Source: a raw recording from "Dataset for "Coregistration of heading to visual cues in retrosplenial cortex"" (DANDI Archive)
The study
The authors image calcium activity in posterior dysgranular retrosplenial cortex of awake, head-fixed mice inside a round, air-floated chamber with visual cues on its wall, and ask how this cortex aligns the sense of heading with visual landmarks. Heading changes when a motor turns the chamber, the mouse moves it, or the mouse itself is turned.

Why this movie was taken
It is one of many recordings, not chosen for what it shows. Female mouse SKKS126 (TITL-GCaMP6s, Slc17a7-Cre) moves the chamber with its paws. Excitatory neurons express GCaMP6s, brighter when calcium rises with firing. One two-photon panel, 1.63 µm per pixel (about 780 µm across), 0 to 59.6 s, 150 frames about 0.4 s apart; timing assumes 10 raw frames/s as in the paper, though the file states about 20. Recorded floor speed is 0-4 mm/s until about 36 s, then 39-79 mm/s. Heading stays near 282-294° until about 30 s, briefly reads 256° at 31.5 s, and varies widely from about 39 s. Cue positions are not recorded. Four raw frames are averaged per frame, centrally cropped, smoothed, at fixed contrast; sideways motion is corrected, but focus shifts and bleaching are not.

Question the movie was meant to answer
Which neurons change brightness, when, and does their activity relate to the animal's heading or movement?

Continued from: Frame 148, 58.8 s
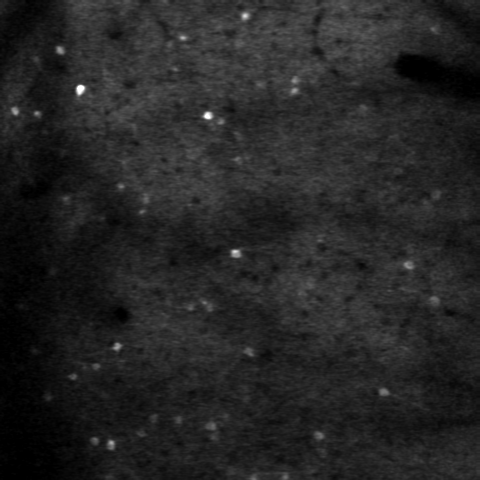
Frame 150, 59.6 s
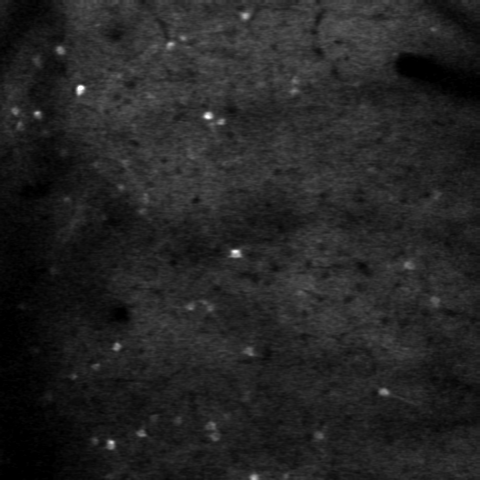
Activity passes between neighbouring excitatory neurons in several places at once, with the mouse still moving the chamber. Beside a thin upper vessel, a soma goes from background to faint at 59.2 s and bright at 59.6 s, as expected when a burst loads GCaMP6s with calcium. At the far left, one cell dims while its neighbour brightens and another emerges below. Two cells near the bottom edge diverge likewise, and a lower-left soma brightens as one close by fades.

The soma near the field's centre and the left member of the pair left of centre stay bright, while the stacked upper-field pair keeps fading. A lower-right cell shows a process about 60 µm long, probably a dendrite, more clearly without its soma brightening much. As that thin vessel also sharpens, slight focus drift may contribute.

The minute ends with turnover seen both at steady heading and during movement. Heading may shape the later sequence, but without matching heading to each activation across repeat visits, tuning is not shown.

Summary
Excitatory neurons of dysgranular retrosplenial cortex help relate heading to visual landmarks. GCaMP6s brightens as spikes bring calcium into them and fades more slowly, so each soma reports recent firing. Here somata often switched on within a step or two but typically took about 2 s to lose half their signal, the pattern of calcium rather than of focus jitter. While the mouse was nearly still and heading stayed near 290°, the active set kept changing, and neighbours in a short row behaved independently. Broad rises in neuropil over the whole field peaked near 7.6, 11.2, 15.2, 17.2, 18.8, 22.8 and 26.0 s, with smaller ones between, suggesting shared excitation; a weaker one came at 35.6 s. Some upper-field cells lit up together at 16.0, 20.4 and 30.4 s. Brief local events included a lobed patch at 22.8 s and a neuron with glowing processes at 29.2 s. The number of bright somata had already fallen by 29 s. When the mouse began moving the chamber, at about 36 s, activity reorganised without a general rise. It thinned by 42.8 s, then rebuilt stepwise from 43.2 s with a different set. One upper-field group faded after 51 s and returned at 56.0 s. The fine background pattern changed slowly through the minute, so slow focus drift probably contributed to gradual changes.

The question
Partly. The movie shows which neurons changed and when, but not heading tuning. The frames at 0, 12.4 and 22.8 s show different active sets at nearly the same heading, so heading alone cannot determine activity. One upper-left soma is lit in these and again at 34.8 and 59.6 s, and a soma near the field's centre, faint at 12.4 s, is bright at 22.8 and 59.6 s, so neither fires only during rest or movement. Sparse activity is not specific to movement: few somata were bright at 13.6 and 29.2 s, while the mouse was still, and more were bright at 50 s, while it moved. The upper cell of a stacked pair switched on at 50.0 and 56.0 s, soon after readings of 169° and 175°, which hints at a revisited heading; but three upper-right cells gained at 46.4 and 48.0 s, near 166° and 299°. Readings 1.5 s apart during fast turning and an uncertain frame rate make alignment insecure.

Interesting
1. The larger broad rises at rest often peaked 3-4 s apart (7.6, 11.2, 15.2, 18.8, 22.8, 26.0 s), with others between. They could reflect fluctuating arousal or shared thalamic or cortical input. Confidence is moderate that they include real activity, since some neurons were recruited with them, and low that they are rhythmic. The glow fell faster than somata faded, so an optical component is possible. Pupil, whisker and field-potential recordings with an activity-independent reference fluorophore would separate state from focus.

2. Fewer somata were bright late in the movie than at the start, but the drop began about 7 s before movement. Slow state change, focus drift or bleaching therefore fits at least as well as an effect of running, whose sign differs between mouse visual areas (PMC8967903). Confidence is low in any movement effect. Repeated stop-start bouts with a reference fluorophore would test it.

3. Processes near the top glowed at 28.4-30.4 s and had faded by 31.2 s, before their soma did, while a patch about 40 µm across flared at 22.8 s. Both could be dendritic calcium entry, from back-propagating spikes or local dendritic spikes. Confidence is moderate for the processes, low for the patch. Fast volumetric imaging of sparsely labelled cells would show whether soma or dendrite leads.

